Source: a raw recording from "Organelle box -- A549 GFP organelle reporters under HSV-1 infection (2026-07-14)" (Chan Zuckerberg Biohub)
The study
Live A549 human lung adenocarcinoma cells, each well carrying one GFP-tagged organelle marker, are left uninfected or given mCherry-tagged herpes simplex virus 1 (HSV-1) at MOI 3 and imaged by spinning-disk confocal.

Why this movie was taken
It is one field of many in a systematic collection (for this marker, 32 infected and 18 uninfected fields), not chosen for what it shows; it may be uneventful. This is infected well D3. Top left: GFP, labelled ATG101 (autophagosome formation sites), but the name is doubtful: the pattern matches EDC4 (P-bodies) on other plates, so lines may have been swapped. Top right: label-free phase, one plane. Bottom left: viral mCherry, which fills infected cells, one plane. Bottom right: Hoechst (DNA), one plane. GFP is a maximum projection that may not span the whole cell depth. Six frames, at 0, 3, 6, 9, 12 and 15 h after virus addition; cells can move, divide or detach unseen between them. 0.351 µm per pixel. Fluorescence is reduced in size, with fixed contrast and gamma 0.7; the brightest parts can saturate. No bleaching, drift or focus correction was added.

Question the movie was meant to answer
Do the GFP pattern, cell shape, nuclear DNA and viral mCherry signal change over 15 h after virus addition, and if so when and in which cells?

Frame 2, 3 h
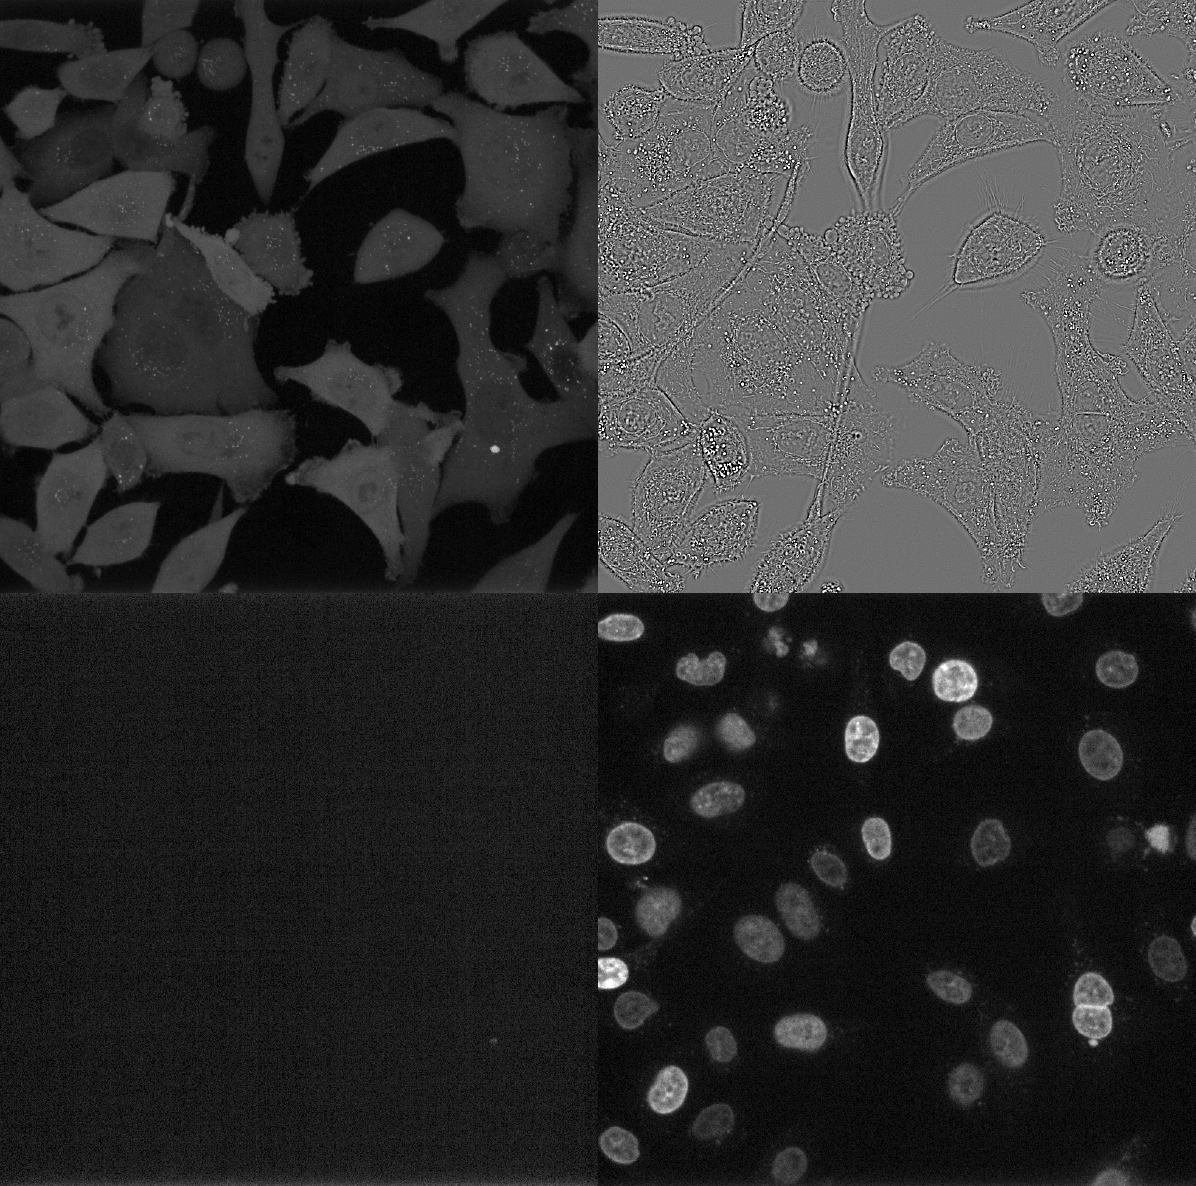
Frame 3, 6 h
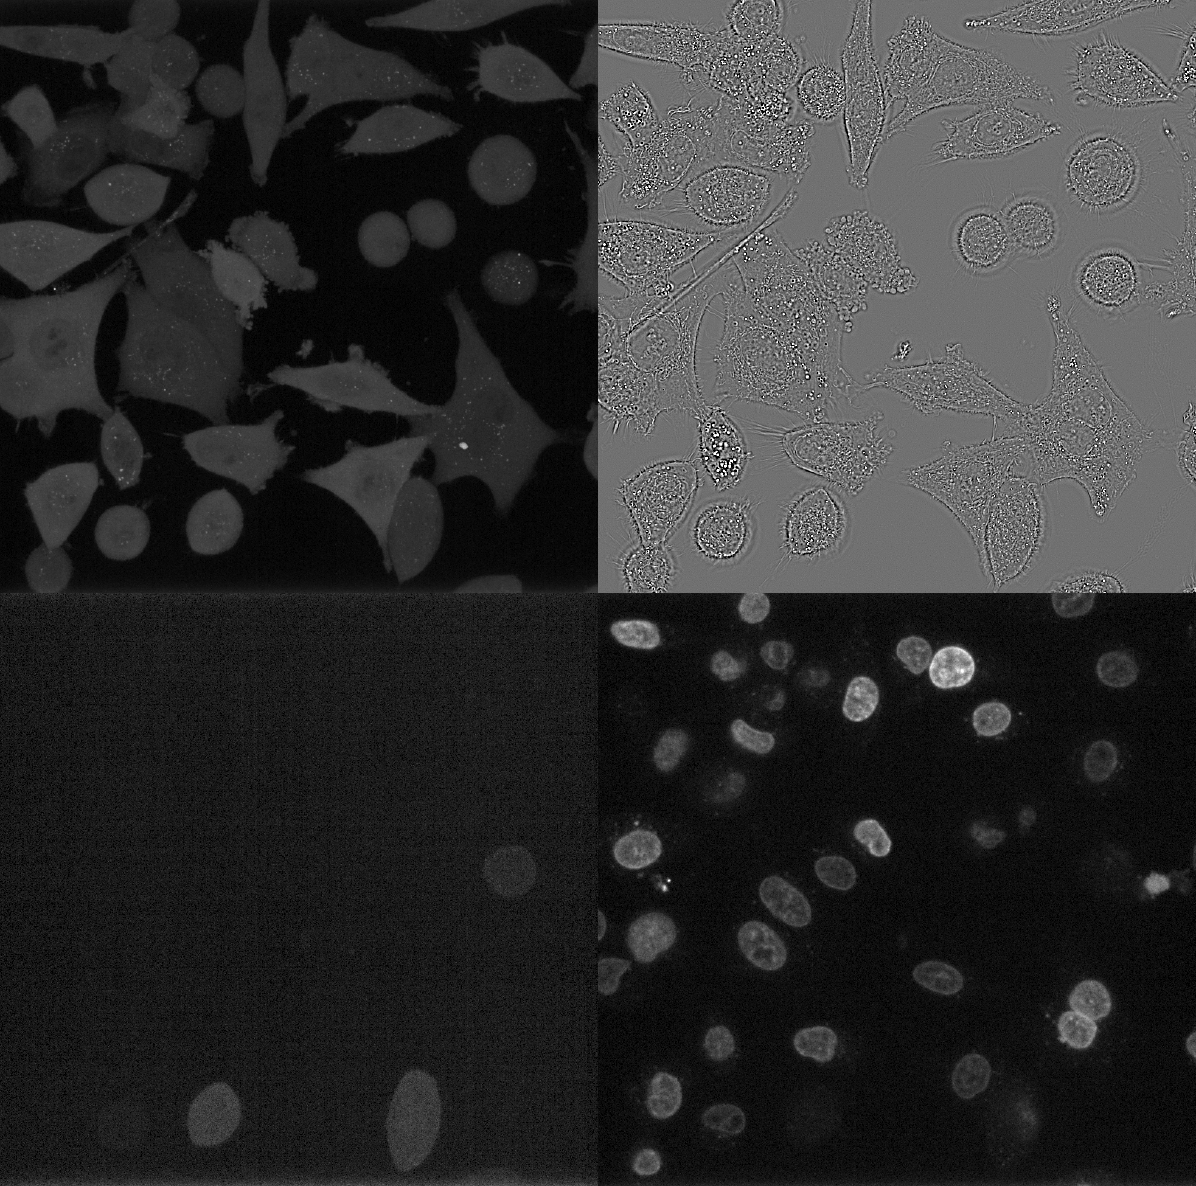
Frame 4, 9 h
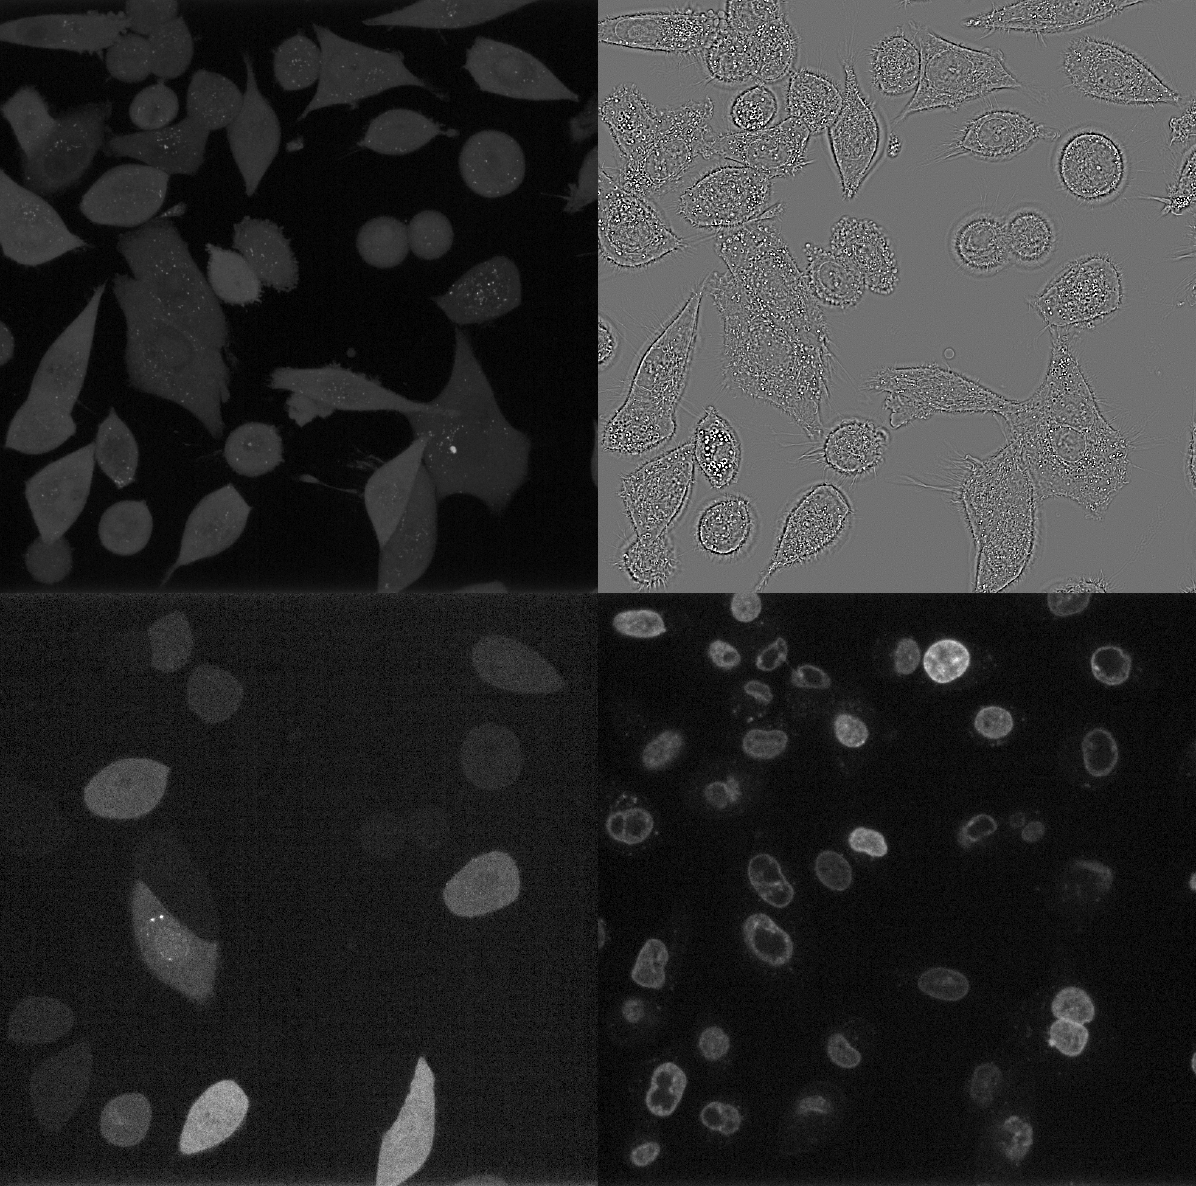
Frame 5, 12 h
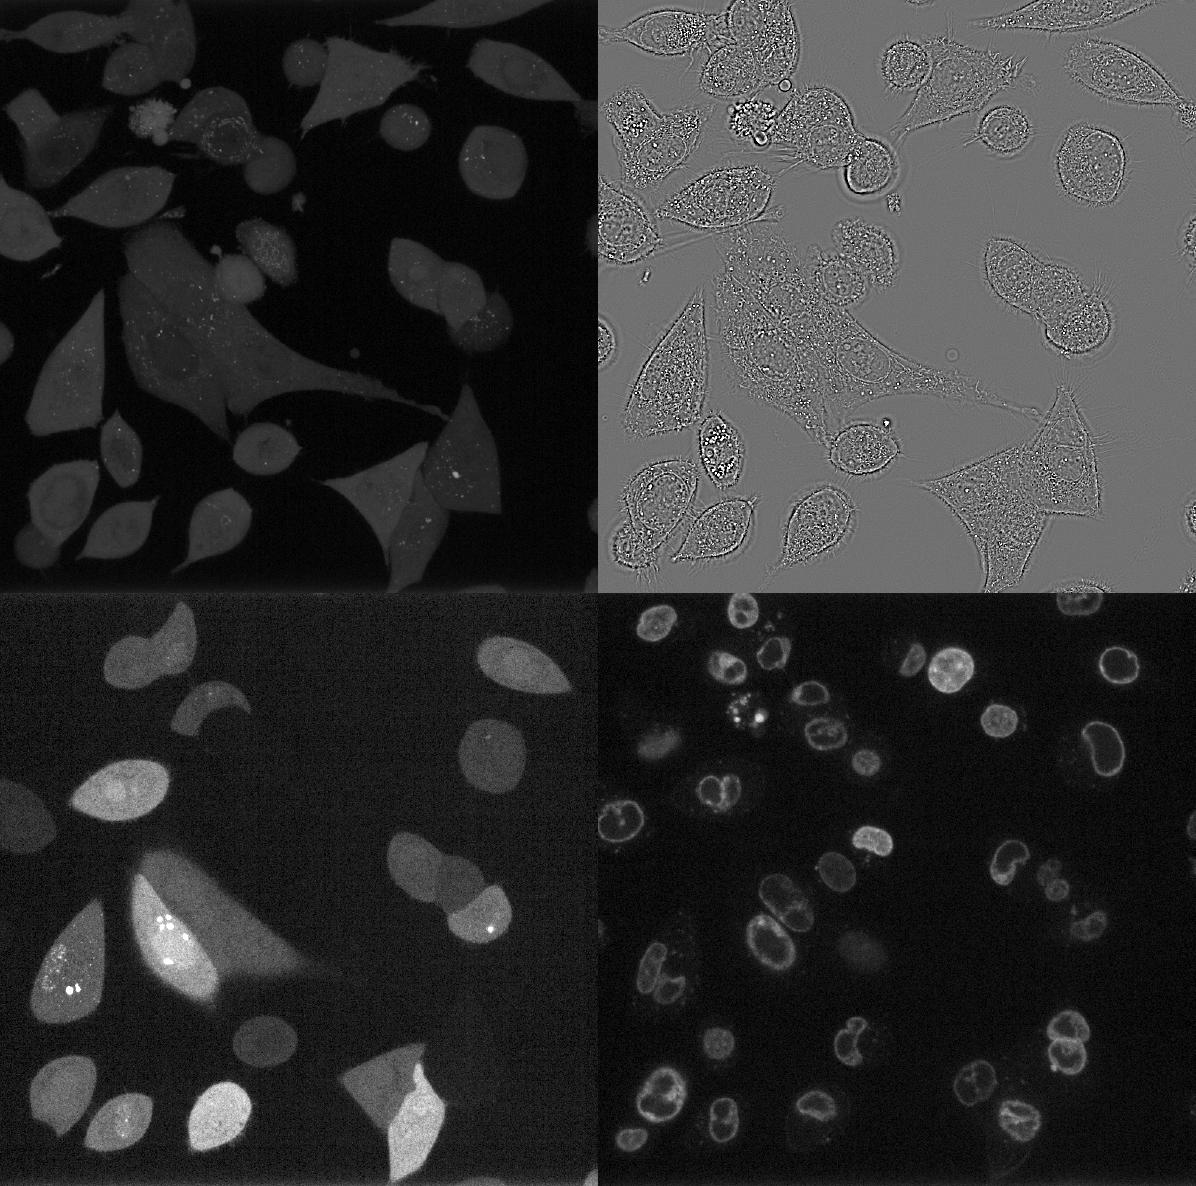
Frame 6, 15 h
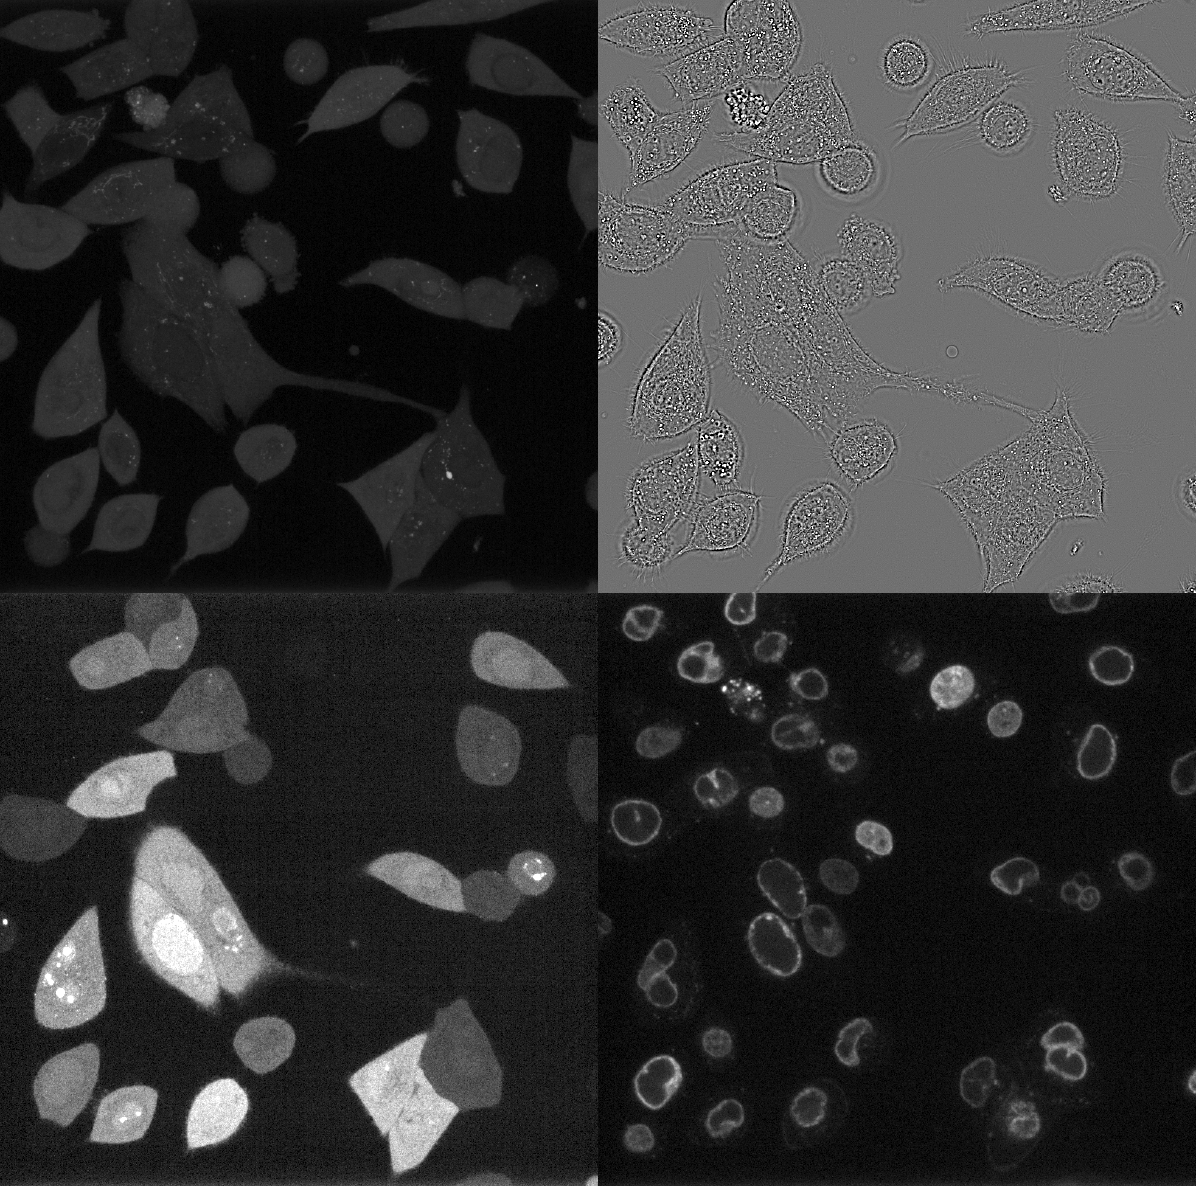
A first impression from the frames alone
Infected cells seem to fuse with negative neighbours while other touching cells keep sharp borders. Seen: pairs with a clear mCherry difference at 9 h (top pair at 12 h) later share one outline, two nuclei and an even mCherry level; GFP also evens out in the central pair. The brightest cell, pressed against the central pair, keeps a sharp mCherry border through 15 h. Established: HSV-1 gB, gD and gH/gL can drive cell fusion, though many strains make few syncytia. Inference: fusion is selective, perhaps set by glycoprotein timing or by the state of the partner rather than by contact alone. The top pair is least certain because a faint GFP step remains.

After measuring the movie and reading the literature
Some herpes-infected lung cells seem to merge
In three of four infected fields, five pairs of touching lung cells appear to merge early in herpes infection into one outline with two nuclei and mixed colours, while seven other touching pairs stayed distinct in colour.

Herpes simplex virus can make infected cells merge, though usually rarely. The decisive tests here, a membrane label, photobleaching or blocking of viral fusion proteins, do not exist for this movie. I could only ask whether two tracers became even in one outline: viral mCherry (one plane) and the cell's own diffuse GFP (maximum projection).

Of three pairs proposed, one is supported by both tracers. The central pair is two separated cells at 9 h (GFP 68 and 115) and one two-nucleus outline at 12 h (78 and 70), with mCherry 185 and 160. A small GFP difference, step 0.14, persists at 15 h and counts against complete mixing. The left pair has even mCherry and one outline, but GFP matched beforehand. The top pair is unresolved because measurements disagree.

Three more pairs in two of three other infected fields look alike. The strongest goes from GFP 145 and 60 to 95 and 97; another from 142 and 191 to 118 and 130, then 115 and 112. A fourth infected field has no clear case. Thus five accepted pairs occur in three of four infected fields, from two wells. No verified event occurred in two uninfected fields, but this control is weak: the automated search found only two of the five accepted events, and it can score only unlike cells.

Neither tracer is sufficient alone. Two touching cells at bottom right reached nearly equal mCherry (step 0.10) while GFP stayed different (0.31) and a seam was visible. Elsewhere, GFP was even while mCherry was not. Overlap in the projected GFP could mimic mixing, although mCherry comes from one plane.

Contact alone does not suffice. Seven of seven chosen contacts between a bright cell and a dim neighbour kept a colour difference, whereas five of five accepted fusions had dim partners (mCherry 37 or less) one frame earlier. This was selected afterwards, shared cells make the counts dependent, and some dim contacts also stayed separate. An early fusion window is therefore only a suggestion.

I put fusion at about 85% for the two strongest pairs and 70-75% for the other three. Viral glycoproteins as cause are inference; the strain is unknown.

The source has no paper. The nearest paper opened, PMC5962101, states that fusion rarely occurs in HSV-1 infection and that a syncytial gB mutant prefers uninfected neighbours. What remains here is a small single-cell example of a known behaviour.

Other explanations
(a) Overlapping or tightly apposed cells with independently timed mCherry: about 10% for D3_13 and lower C3_11, about 20% for the centre and second C3_11 pairs, about 25% for the left pair, about 50% for the top pair. Support: mCherry became nearly even without fusion at bottom right (step 0.10, G 0.31), in S5 of C3_11 (M 0.12, G 0.39 at 18 h) and in the C3_8 bridge pair (M 0.00, G 0.17). Against: it does not explain loss of large GFP steps.
(b) Failed division or older binucleate cells: under 5% for the accepted events, whose nuclei were in separate cells one frame before. It does explain cells already binucleate at 0-3 h, also seen uninfected.
(c) A cytoplasmic bridge or pore without full merger: about 5%, not separable at 3 h.
(d) Engulfment of one cell by another: under 5%; no ringed vacuole around a nucleus seen.
(e) Fusion driven by incoming virions versus newly made viral protein: not distinguishable here. Events at 3-12 h are compatible with newly made protein (inference).
(f) Display clipping: not at 9-12 h for the accepted pairs (M at or below about 520 of 1000).

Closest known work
Nearest opened: PMC5962101 (passages). It states that cell fusion rarely occurs in HSV-1 infections, and that a syncytial gB mutant 'prefers to drive fusion with adjacent uninfected cells', with more fusion at lower MOI in Vero cells. Same: fusion between infected and less-infected neighbours. Different: syncytial mutant or salubrinal treatment and population assays; here single events in A549, strain unstated. What is left as new is only the single-event description and the untested hint of an early window.
PMC10675736 (passages opened): two HSV-1 isolates differ in syncytium formation in Vero cells, one with only a small portion of fusion; fixed cells.
PMC13556964 (passages opened): review describing fusion of infected with adjacent uninfected tumour cells by syncytial HSV-1.
PMC5671993, PMC5676043 (passages opened): single-cell HSV-1 time-lapse; no cell-fusion result in the passages found. The first one's abstract reports onset varying by more than 3 h, which supports rival (a).
PMC9241892 (not opened, abstract): superinfection exclusion; a lead only.

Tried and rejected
MCherry evenness as sole test: rejected (bottom right, S5, C3_8 bridge).
Top pair: checks disagree, so not counted.
GFP evenness as sole test: imperfect. The D3_13 lower chain had a G step of 0.03 at 15 h while M stayed stepped at 0.32, and the main left hit at 6 h looks like overlap. The stable spindle/binucleate pair S3 has a G step of only 0.13-0.15, so it is judged on mCherry (1.26).
Automated search: found 2 of 5 accepted events; missed the centre, left and second C3_11 pairs, so no rate is claimed.
Uninfected A3_1 lower-left nuclei: boundary visible again at 15 h.
C3_8 bottom-edge cell: cut by the edge, not counted.
A check discs that fell on nuclei or outside cells were replaced by a check.
Projection: GFP is a maximum projection, so height or overlap can change GFP and could hide a boundary; mCherry is one plane. Because the two are acquired differently, agreement of both makes a projection artefact less likely but does not exclude it. No averaging over time was used, and fields are excerpts of wells.

